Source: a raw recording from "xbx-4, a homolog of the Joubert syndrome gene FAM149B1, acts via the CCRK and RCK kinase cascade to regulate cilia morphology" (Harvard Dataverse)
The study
The authors study XBX-4, the worm homolog of the Joubert syndrome protein FAM149B1, in sensory cilia. The deposit holds live time-lapses of GFP-tagged XBX-4 in amphid, AWA and phasmid cilia, in wild type and dyf-18 mutants (DYF-18 is the worm CCRK kinase), with kymographs and particle velocities.

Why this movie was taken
It is one of several recordings of phasmid cilia in the tail of live dyf-18 mutants, made to follow the protein over time and compare with wild type. All deposited recordings are included, used or discarded, so particle movement should not be assumed. Grey is XBX-4::GFP, expressed from the xbx-4 promoter (promoter and tag order inferred from the file name). Dendrites and tissue autofluorescence may also be visible. Single plane, 488 nm, 512 x 512 px, 0.133 µm per pixel (field about 68 µm); 210 frames, 0.301 s apart, 0 to 62.9 s. No stimulus is recorded; age, immobilisation and body orientation are unknown. Light smoothing, fixed contrast with gamma 0.5 (bright spots may clip), no bleach correction. The stack was probably motion-aligned: moving black edges and whole-image jumps or rotations may be artefacts.

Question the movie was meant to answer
Where is XBX-4::GFP in phasmid cilia of a dyf-18 mutant, and does any of it move along them during the recording?

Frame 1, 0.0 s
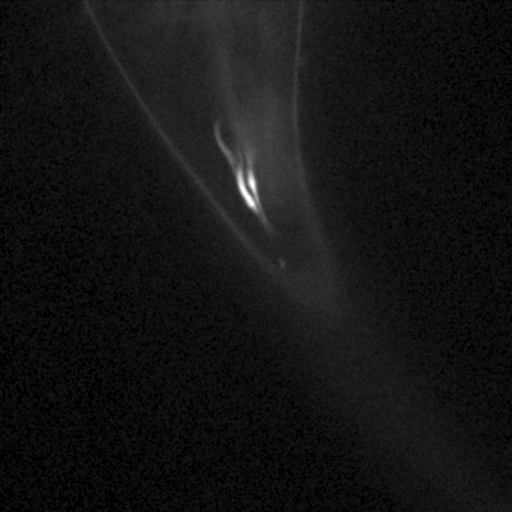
The phasmids are paired chemosensory organs in the worm's tail. On each side, PHA and PHB each send a dendrite backward that ends in one cilium, and the two cilia lie together in a glial channel opening through the cuticle. In C. elegans phasmid cilia generally, doublet microtubules fill the middle segment and singlets the distal one. Kinesin-II and OSM-3 carry intraflagellar transport (IFT) trains toward the tip, and dynein returns them. In other worm sensory cilia, loss of DYF-18 makes cilia too long, partly through the kinase DYF-5 (PMC9391949). Without DYF-18, the recording can test where XBX-4 settles and whether any travels like IFT cargo.

At the start, XBX-4::GFP is strongly concentrated in two neighbouring processes, probably the PHA–PHB pair of one phasmid. One is filled for about 6 µm, while the other has a shorter bright stretch that thins toward the tail tip. Their weaker ends converge posteriorly, probably as cilia entering the shared channel. The bright stretches could be proximal-to-middle cilium, with only the distal segments weak. They could also include the ciliary bases and dendrite endings: wild-type phasmid cilia are about 8 µm long (PMC11043347), and no marker shows where these begin. Faint processes on the anterior side are probably dendrites carrying less XBX-4. The small posterior spot is unidentified and could be autofluorescence near the opening. The signal looks continuous, without separable particles; the core of both bright stretches clips, and one frame cannot reveal transport.

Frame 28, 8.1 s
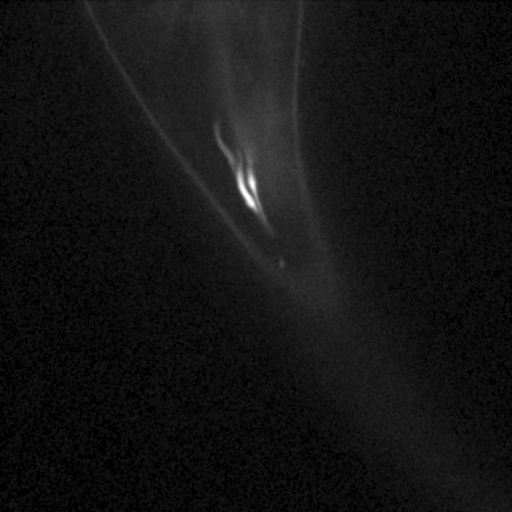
The two XBX-4 pools keep their place over these 8 s, but a little XBX-4 seems to leave the shorter cilium's pool toward the tip. From about 4.5 s a faint brightening separates from the posterior end of that pool and creeps roughly 1 µm along the thin part, at about 0.3 µm/s. It passes close to the longer cilium's bright end, whose stray light lowers confidence. Otherwise the converging distal parts stay weak, the presumed dendrites stay faint, and neither cilium lengthens or shortens.

That is slower than the roughly 0.7 µm/s of wild-type middle-segment IFT in C. elegans, at which a train would cross the 6 µm filled stretch in about this time. It is closer to kinesin-II, which averages about 0.5 µm/s in worm cilia (PMC7018031) and 0.1 to 0.35 µm/s while crossing the phasmid transition zone (PMC11043347). Which motor, if any, moves this XBX-4 is a guess.

The dense pools themselves stay level. Balanced entry and return, diffusion, or binding to the axoneme or membrane could each hold them constant.

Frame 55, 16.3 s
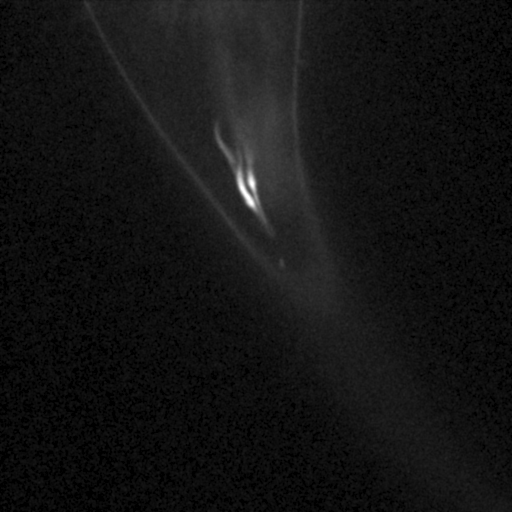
XBX-4 still occupies the same compartments, with two dense pools, weak converging distal parts and faint anterior processes, while faint patches keep creeping toward the tip. The first fades at about 10 s where the two thin parts merge. Another appears there at about 13 s and advances at roughly 0.25 µm/s through 16 s; it may be the same material after a pause. These patches are only about a tenth brighter than their surroundings, so each alone is weak evidence, but both head tipward. The overall profile is therefore maintained by retention or balanced exchange while a small fraction moves.

Three faint anterior strands approach only two bright processes, so they cannot all be simple PHA and PHB dendrites. The outer curved strand meets the anterior end of the longer pool and could be a dendrite, a branch or periciliary extension, or a process of another ciliated neuron passing nearby; a single plane cannot settle this.

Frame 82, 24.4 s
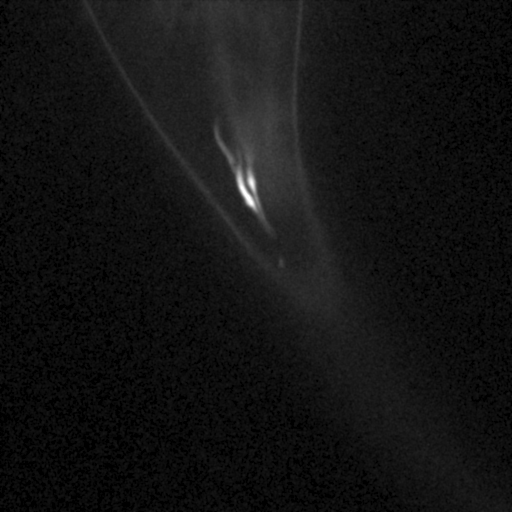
XBX-4 stays in the same compartments through 24 s, and the faint patch in the converging distal part creeps on toward the tip. It covers about another micrometre at roughly 0.25 µm/s and is lost at about 20 s, short of the visible end. The shorter cilium's pool dims by nearly a tenth and the anterior part of the longer pool by a few per cent, while the distal parts keep their signal. Bleaching or slight tilt is the simplest cause of the pool loss, because the patches are too faint to account for it.

The test for faster transport is now useful. Packets moving at 0.7 µm/s and about a fifth brighter than the distal part, or adding a twentieth to the shorter pool, would be detectable, and repeated ones are not seen. Weaker trains, or diffusing molecules, could still be hidden. The outer anterior strand keeps its shape and weak signal, with no visible delivery into the process it approaches, and its identity remains open.

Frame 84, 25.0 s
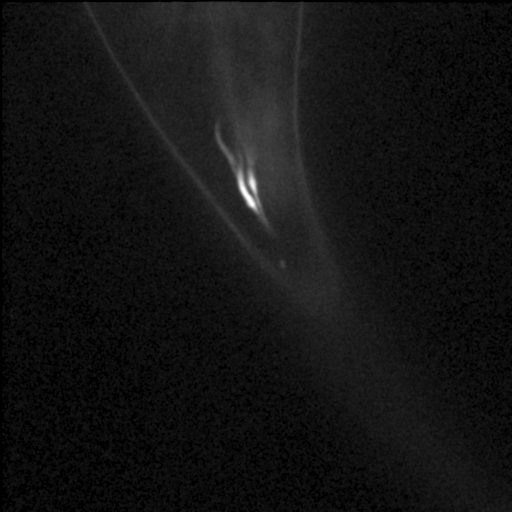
XBX-4 does not visibly redistribute in this 0.6 s. Both dyf-18 cilia keep their dense pools, the converging distal parts stay weak, and no packet separates from either pool. The two cilia, the outer anterior strand and the posterior spot shift together by roughly 0.2 µm in a single step, so this is stack alignment rather than XBX-4 travelling inside a cilium.

The interval is too short to test transport well. At the wild-type middle-segment IFT rate, a train would advance only about 0.4 µm, not far beyond the optical blur and the shift itself. A small train within the dense pool would therefore be easy to miss. The unchanged profile still fits XBX-4 held on the axoneme or membrane, or a pool in balanced exchange, and adds no evidence for one over the other.

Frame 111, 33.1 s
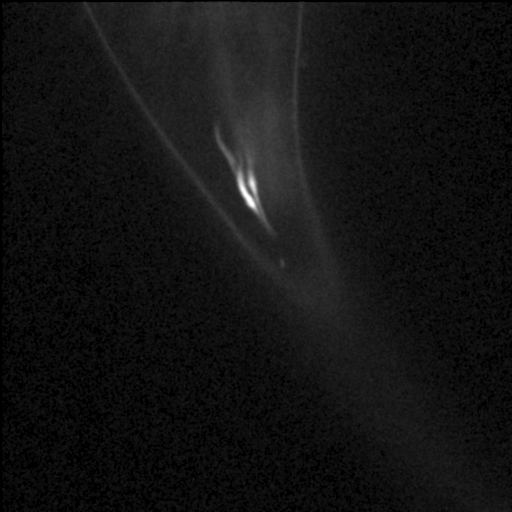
A brighter patch of XBX-4 enters the converging distal part, and it is moving. The patch stands out from about 30 s where the two thin parts meet, 15 to 20% above its usual level, and by 33 s has advanced roughly half a micrometre toward the tip. The distal part as a whole gains about a tenth over the same seconds, which is why it looks clearer.

A focus change alone should brighten the distal part everywhere at once, whereas this gain is local and shifts along the cilium. The cilium does not swing sideways enough to explain it, although a bend travelling through the focal plane cannot be excluded. Slow tipward transport of XBX-4, in one or both of the merged cilia, is therefore the better reading.

The shorter cilium's pool and the far end of the outer strand grow fainter, along with the posterior spot, so gradual bleaching probably contributes there. The longer cilium's dense pool persists through 33 s, so most XBX-4 is retained or in balanced exchange.

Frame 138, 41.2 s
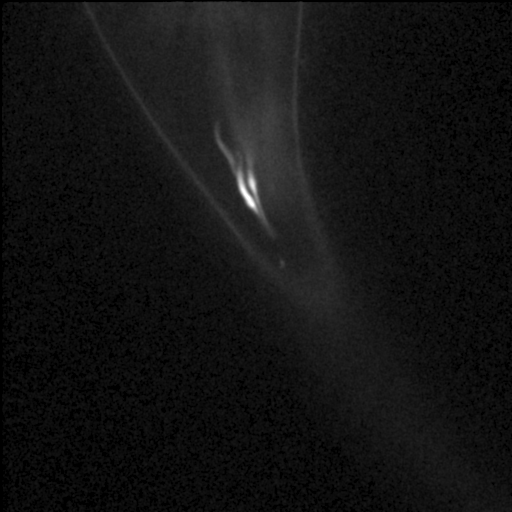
The patch of XBX-4 in the distal part keeps travelling toward the tip, at about 0.4 µm/s, until roughly 36 s. It fades more than a micrometre short of the visible end, and the distal signal then settles back. The route and timing fit a packet carried along an axoneme and then dispersing or dropping below the background, although neither ending is seen. At about half the wild-type middle-segment IFT rate, it may ride slowed trains or kinesin-II alone; that remains a guess without a motor marker.

The large pools do not follow it. The outer strand and posterior spot also stay level or slowly dim, so the distal rise and fall is not shared across the tail as a simple refocus would require.

In the longer cilium, the broadest and brightest XBX-4 lies toward the posterior half of the filled stretch, just before the signal drops sharply. XBX-4 may be held near a middle-to-distal transition, or at the ciliary base if the thin part is the cilium itself; clipping, curvature through the focal plane and the lack of an axoneme marker leave this open.

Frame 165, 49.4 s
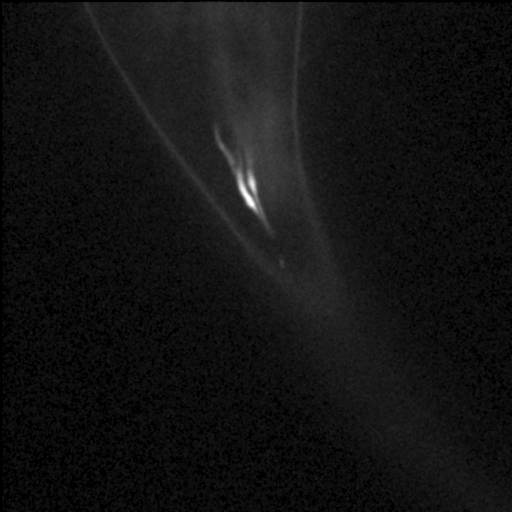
XBX-4 still holds its established profile at 49 s, with no net emptying or change in reach, while another faint patch leaves the shorter cilium's pool. It separates at about 44.5 s and creeps some 1.3 µm along the thin part by 49 s, at roughly 0.3 µm/s, close to the pace of the earlier patches. It again runs beside the longer cilium's bright end, so its start is less secure than movement farther out.

The shorter cilium's thin part can be followed alongside the longer one before they merge, supporting two cilia converging toward a shared channel, both carrying some XBX-4 distally.

In wild-type distal segments, OSM-3 moves IFT at roughly 1.2 µm/s, so a train would cross the roughly 4 µm weak stretch in about 3 s. Nothing that fast is evident. This argues against repeated, strong XBX-4 trains at the OSM-3 rate, but not against weak ones or diffusion.

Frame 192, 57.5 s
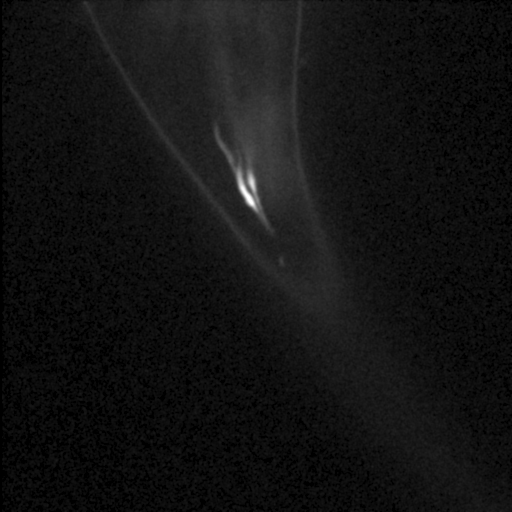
The brightest event in the distal part so far comes at 51 to 53.5 s. XBX-4 signal rises by about a quarter over roughly a micrometre where the thin parts have merged, then vanishes within about 2 s. It follows the arrival of the slowly moving patch just upstream, so patches may have met or paused there. It hardly moves itself, however, and a brief local refocus cannot be ruled out. At about 54 s another faint patch leaves the shorter cilium's pool and starts tipward at roughly 0.25 µm/s.

The pools change little in shape: the longer cilium still carries its heaviest load toward the posterior half of its filled stretch, and the shorter one keeps its compact, slowly dimming stretch. The cilia and outer strand shift together by about 0.1 µm in steps that reverse from frame to frame, so that is stack alignment.

The repeated tipward patches show that at least some XBX-4 is mobile, while the large pools show no net drift. Local bleaching and recovery would test how much of the pool exchanges.

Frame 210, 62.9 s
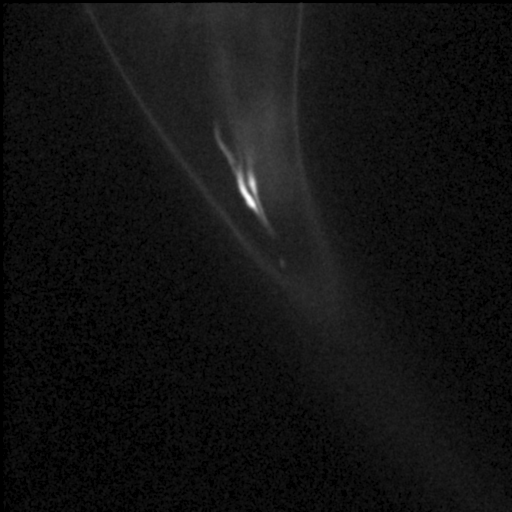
XBX-4 ends the recording in essentially the compartments where it began, with the last faint patch still creeping tipward along the shorter cilium's thin part, to about 62 s. Both dyf-18 cilia still hold dense pools, the longer one most strongly in the posterior half of its filled stretch, and a weaker amount extends into the converging distal parts. The cilia and posterior spot move toward the tail tip together by about 0.2 µm in one abrupt step, so this is stack alignment, not transport.

Since the start, the shorter pool and the anterior part of the longer one have lost about a third of their signal, whereas the distal parts have kept theirs. Uniform bleaching would have dimmed both. Slight tilt, or replenishment of the distal parts by tipward XBX-4, could account for the difference, and the movie does not separate them.

DYF-18 is therefore not strictly required for XBX-4 to reach these thin distal parts, nor apparently for some to move slowly along them, assuming the mutation removes its function. Whether losing DYF-18 changes the speed, or causes the posteriorly weighted pool, needs the wild-type comparison and an axoneme or transition-zone marker.

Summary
The PHA and PHB sensory neurons each extend one cilium into a shared channel in the tail. IFT motors carry cargo along such cilia, while binding and diffusion also set where a ciliary protein sits. In this dyf-18 mutant, XBX-4::GFP was already concentrated in two neighbouring processes at 0.0 s, probably a PHA–PHB pair. It filled about 6 µm of one and a shorter stretch of the other, with less in the converging distal parts and faint anterior processes.

That distribution persisted to 62.9 s, without visible ciliary growth or shortening. Within it, faint patches of XBX-4 crept from the shorter cilium's pool along the thin distal part toward the tip, at about 0.2 to 0.4 µm/s. The clearest ran from about 30 to 36 s; weaker ones began near 4.5, 13, 44.5 and 54 s, and a brief, nearly stationary brightening came at 51 to 53.5 s. The shorter pool and the anterior part of the longer one lost about a third of their signal while the distal parts kept theirs. Bleaching with slight tilt, or distal replenishment, could explain this.

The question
Location is fairly clear: XBX-4::GFP lies in two dense pools and, more weakly, in the converging distal parts. Which compartment the pools occupy is not settled. They could be proximal-to-middle cilium, or include ciliary bases and dendrite endings, because other dyf-18 recordings in this set show bright stretches much longer than the roughly 8 µm of a wild-type phasmid cilium (PMC11043347).

Movement is probably present. Patches shift tipward along the thin part more consistently than chance alignment would give, while the outer strand shows no such movement and no return movement stands out. The patches are only about 10 to 25% above their surroundings, some pass beside the brighter cilium, and a bend travelling through focus cannot be fully excluded. Repeated packets at the wild-type middle-segment rate of about 0.7 µm/s were not found, though weak or rare ones could be missed. Most XBX-4 shows no net movement, and retention or balanced exchange could maintain it.

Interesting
First, the patches are slow. Their speed is nearer to kinesin-II, about 0.5 µm/s in worm cilia (PMC7018031) and slower still in the phasmid transition zone (PMC11043347), than to OSM-3. One wild-type recording of the set shows tipward streaks at a similar 0.3 to 0.5 µm/s, so the slowness need not come from losing DYF-18. I am fairly confident of the direction, less of the speed and not of the motor; imaging XBX-4 together with an IFT protein in both genotypes would test it.

Second, the longer cilium carries its strongest XBX-4 signal in the posterior half of the filled stretch, just before a sharp drop, and the two pools are unequal. This could mark retention at a middle-to-distal transition or at the ciliary base, and one process may simply tilt out of focus. I am confident of the pattern but not its cause; unclipped z-stacks with axoneme and transition-zone markers, in wild type and after dyf-18 rescue, would decide.

Third, an outer curved strand carries weak, fairly even XBX-4 signal up to the anterior end of the longer pool. It could be a PHA or PHB dendrite, a periciliary extension, or possibly another ciliated neuron such as PQR. Its presence is clear, its identity a guess; neuron-specific membrane markers and z-stacks could identify it.

